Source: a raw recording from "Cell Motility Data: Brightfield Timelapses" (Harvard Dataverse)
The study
The authors embed human lung fibroblasts (CCL-151) in light-crosslinked 3D PEG-peptide hydrogels carrying the RGDS adhesion peptide, with 0 or 10 mM of a self-assembling collagen-mimetic peptide linker (CMP1a), to test how the matrix affects cell motility.

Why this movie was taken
It is one of a set of routine recordings (three gels per condition, two fields per gel, one session), not chosen for what it shows. This is the control, 0 mM CMP1a, gel 1, field 1. Grey is transmitted light (laser-scanned brightfield, 10x/0.3); there is no fluorescent marker. 25 frames, 30 min apart, cover 0 to 12 h, about 24 to 36 h after encapsulation, at 37 C and 5% CO2. The field is 639 µm wide (1.248 µm per pixel). No stimulus is recorded. Each frame is one fixed plane from a z-stack, so cells above or below it are blurred. Drift is uncorrected: the whole field shifts in steps of up to about 20 µm, and focus and background brightness can change. Motion shared by all objects is gel or stage drift, not migration.

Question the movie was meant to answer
Do cells in the gel without collagen-mimetic peptide change shape or position relative to their surroundings over 12 h, and if so, how?

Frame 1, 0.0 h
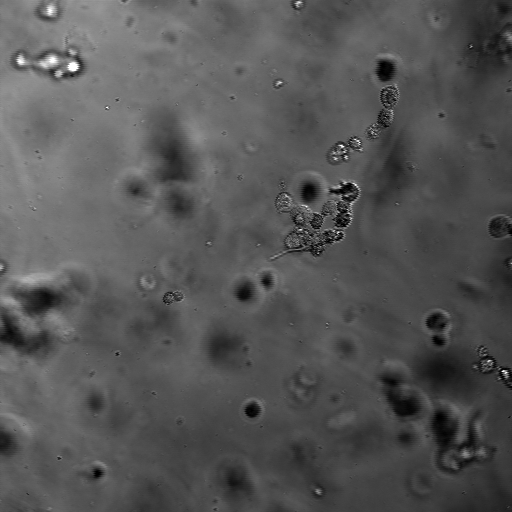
Lung fibroblasts sit singly and in clumps inside a synthetic PEG-peptide gel, about a day after encapsulation. RGDS peptides give their integrins a foothold. In a soft tissue or gel, a fibroblast normally pushes out actin-rich protrusions, anchors them through integrins and pulls with actomyosin. In PEG networks generally, the mesh is far finer than a cell, so spreading or moving also requires proteases to cut the crosslinks, or a pre-existing gap; whether this gel is protease-cleavable is not stated, though it probably is. This control lacks the collagen-mimetic assemblies, so it tests what adhesion and the basic network alone allow.

At the start, most cells in focus are still round and granular, roughly 12 to 25 µm across, as expected of cells confined soon after encapsulation. Many touch in chains and a central cluster, which could reflect incomplete dispersal at gelation or early aggregation. The exception is a thin, straight process, about 45 µm long, reaching from the lower edge of that cluster into the gel, probably a fibroblast protrusion. Some cell material near the lower right also looks elongated, but it is out of focus. Roundness does not separate confined living cells from dying ones, and one frame cannot show movement.

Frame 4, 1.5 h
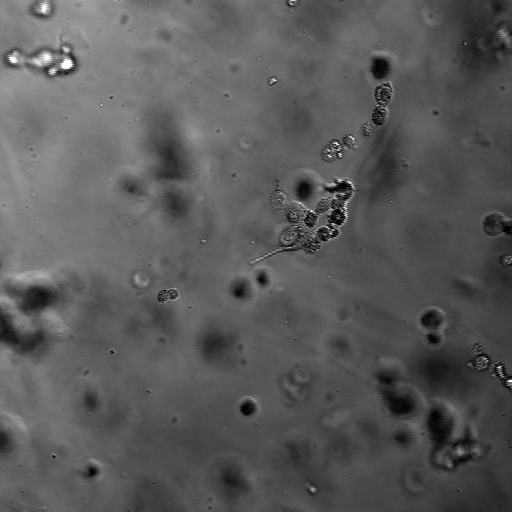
The fibroblast at the lower edge of the central cluster is actively extending its process into the gel. Measured against neighbouring cells, which cancels the shared drift, the tip advances about 20 µm in 1.5 h, in similar steps each half hour, while the proximal end stays at the cluster. This supports the earlier reading of a living protrusion. Steady growth along one narrow, nearly straight path fits cytoskeletal extension with integrin grip on RGDS. The tip is probably cutting the network locally or following an existing gap, which brightfield cannot distinguish. No cell body has visibly followed it, so this is protrusion, not yet migration.

Most other cells, including the chain above the cluster, stay round and keep their relative places, so RGDS alone is not making every cell spread. One small cell inside the cluster becomes more oval. The upright arm in the lower-right cell material fades, through either retraction or a focus change.

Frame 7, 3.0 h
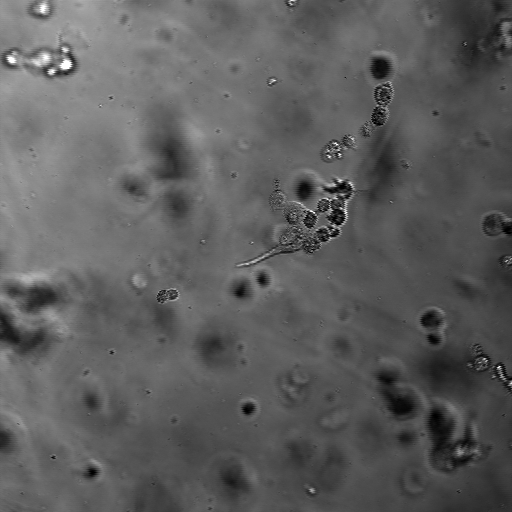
The process-bearing fibroblast keeps extending, then abruptly thickens its process. The tip gains roughly 15 µm relative to steady neighbours, reaching about 80 µm from the cluster, with a middle step in which it barely moves. In the last half hour the basal shaft widens from about 5 to 8-9 µm, suggesting that cytoplasm and cytoskeleton are filling a path the tip opened. The rounded cell lying over the base loses its crisp outline. It may be feeding material into the process, but a blurred, bright body also appears along its outer edge, so movement in depth or a focus change could explain the lost outline. The base has not left the cluster, so translocation is still not shown.

At the cluster's upper far edge, a hair-thin thread about 15 µm long becomes distinct, possibly a second exploratory protrusion. The cell that had become oval is round again, so its change was not stable spreading. The blurred mass at the left edge changes form while nearby cells hold steady, suggesting reshaping or movement in depth. In the lower-right material the upright arm remains discernible, so its earlier fading was probably focus rather than retraction. Most other cells remain round and in place.

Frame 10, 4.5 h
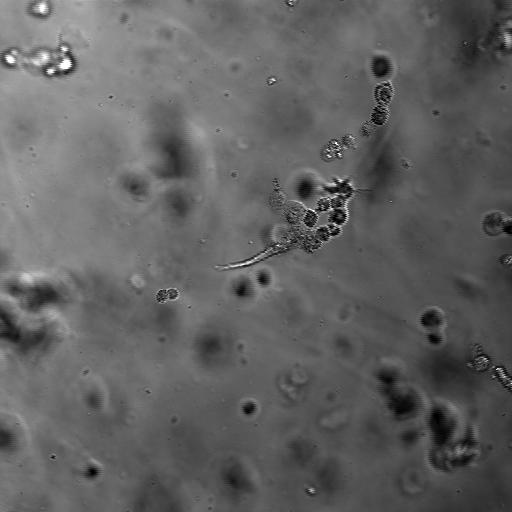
The process-bearing fibroblast is speeding up its invasion of the gel, and its body appears to be following. Against the stationary paired cells nearby, its tip gains about 27 µm, more than in either earlier interval, moving forward in every half hour. At 3.5 and 4.0 h the front ends in a faint, thin segment ahead of the thicker shaft, as if a fine leading protrusion goes first and is then filled. The exact rhythm within the interval depends on whether that faint tip is counted.

At the base, a granular swelling about 10 µm wide fills the shaft by 3.5 h and ends bluntly just outside the cluster. This is probably the cell body squeezing into the path, a step from protrusion towards translocation. The process reaches roughly 105 µm from the cluster and bends slightly toward its tip, so the cell is not confined to a straight track. The rounded cell over the base further loses its outline, but the blurred bright body beside it also grows, so these could be two cells overlapping at different depths.

The thread on the cluster's far side persists and is a few micrometres longer, favouring a real, slow protrusion, and its cell now bears several short spikes. Most other cells stay round and in place.

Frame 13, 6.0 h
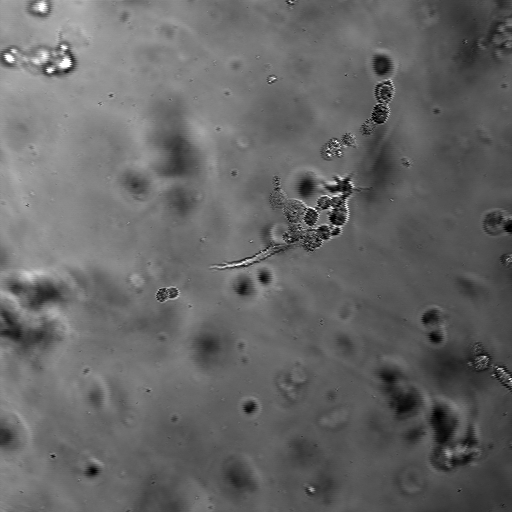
The leading fibroblast's front has nearly stalled while its body keeps moving forward inside the process. Against the paired cells nearby, the tip gains only about 6 µm in 1.5 h, compared with about 27 µm in the previous interval. Over the same time the broad, granular part of the shaft shifts roughly 8 µm toward the tip, and the stretch joining the cluster thins behind it. This fits the sequence described for dermal fibroblasts in degradable PEG gels, where elongation and attachment precede cell-body translocation (PMC3857815). Actomyosin is probably drawing the body along a path the front has already opened. The tip may be waiting on new adhesions or local network opening; denser gel ahead is equally possible.

The process is still about 110 µm long and remains joined to the cluster, so the rear has not let go. A granular outline is again distinct beside the base, in the place where the earlier rounded cell lost its edge. That cell therefore probably stayed behind, overlapped for a time by the passing body. A thin, straight strand also becomes distinct across the inside of the cluster; its owner is unclear.

The far-side thread persists with little clear growth. Most other cells remain round and in place.

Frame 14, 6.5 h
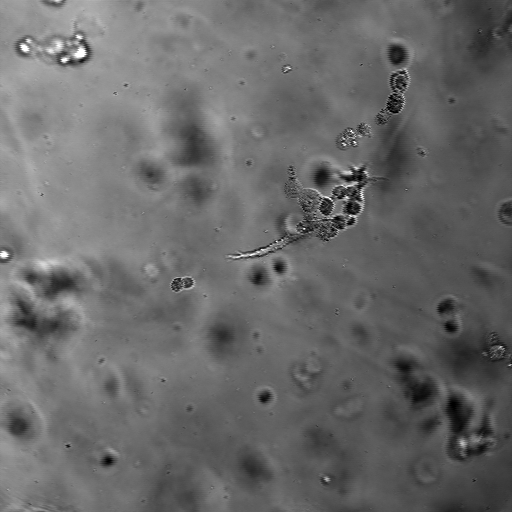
The leading fibroblast has stopped advancing at its tip but is still reshaping behind it. The whole field shifted by about 22 µm, yet relative to the paired cells nearby the tip is unchanged or has slipped back by about 2 µm, too little to call retraction. The stall at 6.0 h has therefore become a pause, and a second short prong beside the tip suggests the front is probing sideways rather than withdrawing. A process that keeps its length and gentle curve is probably still anchored along its shaft. Waiting for the network ahead to loosen would look the same.

Next to the cluster the shaft narrows from about 10 to 7 µm, while the granular stretch farther along becomes fuller. This continues the forward emptying seen at 6.0 h, with cell contents passing from the rear into the middle of the process. The base still joins the cluster, so the cell has not fully translocated.

The far-side thread persists without clear growth. The rounded chain, the paired cells and the blurred mass at the left shift together, showing gel or stage drift rather than migration.

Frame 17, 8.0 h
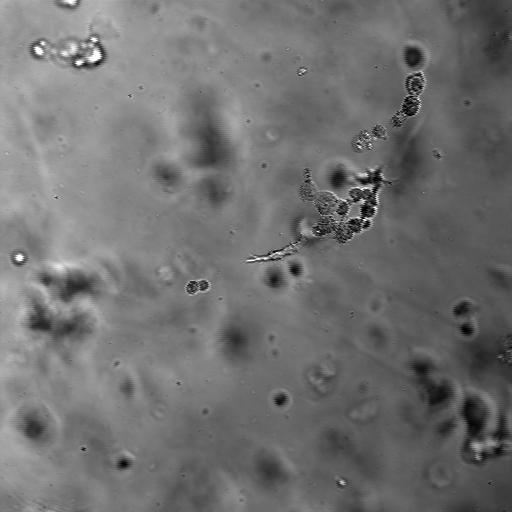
The leading fibroblast pulls its body forward while its tip slips slightly back. Against the paired cells nearby, the tip loses about 4-5 µm in 1.5 h and stays forked. Over the same time the front of the broad granular region moves roughly 15 µm toward the tip. The two ends are therefore being drawn together, which fits actomyosin contraction between a front that mostly holds and a rear that is yielding.

The proximal shaft tapers progressively until only a thin, blurred link reaches the cluster, leaving roughly 75 µm of well-defined process. The fibroblast may be releasing or drawing in its rear, but a speck in the gel beside it is also losing its bright contrast, so the focal plane is drifting and detachment is unproven. The granular cell at the base is clearly round and stays with the cluster, so it is probably a separate cell.

The far-side cell is more active than its thread alone suggests. A thicker stub about 10 µm long grows beside the thread, and by 8.0 h a tapering process extends about 25 µm from its body along the cluster edge, although it partly overlaps a neighbour. The original thread fades at 8.0 h after being distinct at 7.5 h, which could be focus rather than retraction. Most other cells remain round and move only with the shared drift.

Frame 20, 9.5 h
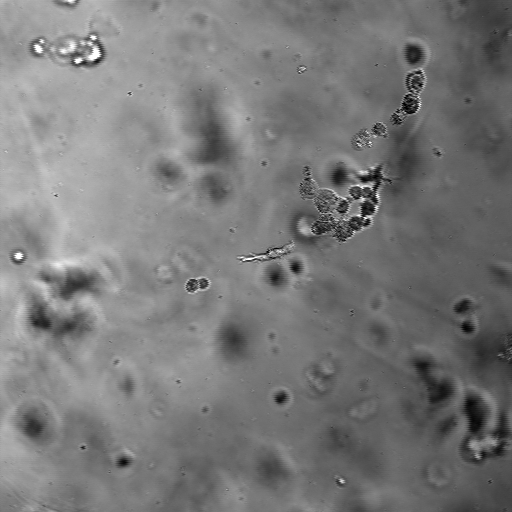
The leading fibroblast is migrating as a short, compact unit: both of its ends and its body now shift the same way. Its front moves first. Relative to the paired cells, the tip advances about 8 µm in the first half hour and only about 3 µm more over the next hour. The broad granular region, probably the body, moves on by roughly 8 µm, and the visible rear draws in more gradually by about 10 µm. The cell therefore keeps a visible length of about 70-75 µm. This order fits mesenchymal migration, with a new front grip followed by actomyosin pulling the body and rear through the opened path. The slight backward slip up to 8.0 h was probably contraction before the front advanced again.

No in-focus link now crosses the gap of roughly 25-30 µm to the cluster. Rear release would explain this, but a nearby speck reverses from bright to dark contrast over the same period, so a thin tether may simply have left the focal plane. The blurred bright body at the cluster's edge also keeps growing more prominent, which drift in focus or a cell shifting in depth would both produce.

The far-side cell holds its process along the cluster edge and its short stub, and its fine thread persists faintly. Most other cells stay round and in place.

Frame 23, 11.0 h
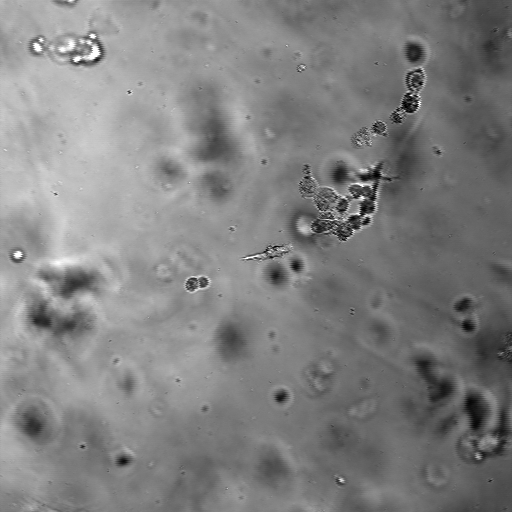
The leading fibroblast has stopped gaining ground and is shortening. Relative to the paired cells, its tip wavers, pulling back, recovering, then withdrawing again to end about 6-7 µm behind its 9.5 h position. The rear edges forward only about 3 µm, so the visible cell shrinks from about 73 to 63 µm. The forked front collapses to a single spike while the granular body, still toward the rear, looks fuller. Actomyosin contraction is probably outpacing tip protrusion and grip, drawing cytoplasm back into the body. The body itself gains little, so after several hours of forward movement the cell has paused again.

No in-focus link to the cluster is visible, but a fine line sharpens along the cluster edge facing the cell by 11.0 h. It could be part of an out-of-focus tether or a new process from a cell that stayed behind, so release of the rear remains unproven.

The far-side cell keeps its stub and its process along the cluster edge, which ends a few micrometres shorter. Its fine thread varies in sharpness from frame to frame without steady growth. The paired cells and rounded chain keep their shapes and relative places, so active motility remains limited to very few cells.

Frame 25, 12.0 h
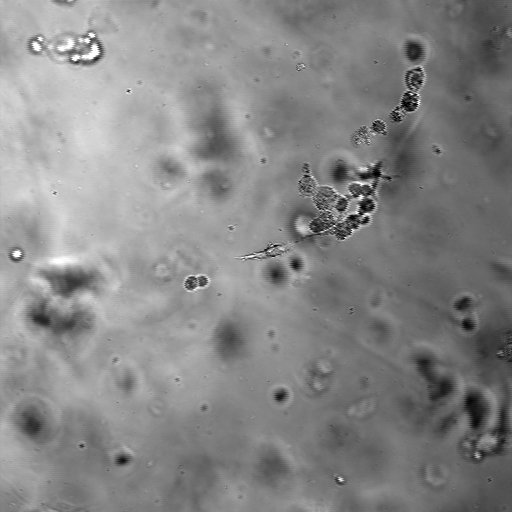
The leading fibroblast is probing forward again, and a thin strand now joins its rear to the cluster. Relative to the paired cells, the tip holds still for the first half hour, then advances about 7-9 µm, regaining roughly what it lost by 11.0 h. The granular body does not follow, so this is renewed protrusion rather than translocation, although a slight focus change may exaggerate the gain.

The strand becomes visible from the cluster side. Its portion along the cluster edge is already present at 11.5 h, ending in a small dark knob, and at 12.0 h it bridges the remaining gap to the fibroblast's rear. An existing retraction fibre coming back into focus would give this if it were tilted. A new process from a cluster cell, following the path the fibroblast opened, would look the same. One plane cannot separate them, so whether the fibroblast ever let go of the cluster stays open.

The far-side cell keeps its thread and stub but withdraws about 10 µm of its process along the cluster edge. Over 12 h, this control gel permits long protrusion and real but limited body displacement in one cell, and shorter, reversible protrusions in another. Most other in-focus cells remain round and in place.

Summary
Fibroblasts move through a matrix by extending actin protrusions, gripping through integrins (here on RGDS) and pulling with actomyosin. In a fine PEG mesh they probably must also cut crosslinks or use gaps; in a comparable degradable PEG gel, fibrosarcoma cells could not migrate when proteases were blocked (PMC3857815). None of these molecules is visible here.

One fibroblast at the lower edge of the central cluster goes through most of this cycle. Its process, about 45 µm long at 0 h, grew to roughly 105 µm by 4.5 h, fastest between 3 and 4.5 h, then stalled by 6.5 h. A broad granular region, probably the cell body, entered the process by 3.5 h and moved about 30 µm toward the tip by 9.5 h, much of it while the tip was stalled. The cell shortened by 11 h and probed forward again by 12 h, when a thin strand joined its rear to the cluster. Its tip ended about 75-80 µm beyond its starting point relative to the paired cells, with most gain before 6 h. Most other in-focus cells stayed round and in place.

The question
Partly answered. Cells in this control gel can change shape and position, but very few in this field did. The frames from 0 to 4.5 h clearly show one cell elongating relative to the paired cells, and those from 3.5 to 9.5 h show its bulk following. A single, slowly drifting focal plane leaves its origin and rear attachment uncertain, and the strand at 12 h may be an old tether or a new process from the cluster. A second cell, at the cluster's far side, grew a thread, a stub and a process along the cluster edge that later partly withdrew. The rounded chain and paired cells moved essentially with the shared drift. One field cannot give the motile fraction: fields from two other control gels of the same session contain many more elongated cells, so this field is a quiet example. It cannot show any effect of CMP1a.

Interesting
1. The leading fibroblast's front and body moved at different times: the tip ran ahead, then waited while the body came forward. Network cutting or adhesion turnover may limit the front, and contraction the body; fairly sure of the order, unsure of the cause. Test with protease and myosin inhibitors, non-cleavable crosslinks, and actin and paxillin reporters imaged every few minutes.

2. The strand at 12 h may be a retraction fibre or a neighbour's process entering the path the first cell opened. Moderately sure it is real, unsure what it is. Membrane labelling in two colours with full z-stacks would show ownership; laser-cutting the strand would show whether the cell then moves or recoils.

3. The far-side cell already had a stubby arm beside it at 0 h, became star-shaped by 6 h and held a process about 25 µm long along its neighbours from about 8 to 9.5 h. It may be guided by cell surfaces rather than by the gel; moderate confidence in the shape change, low in the cause, because cells overlap. An actin reporter with z-stacks and a sparse-labelled cluster would test this.

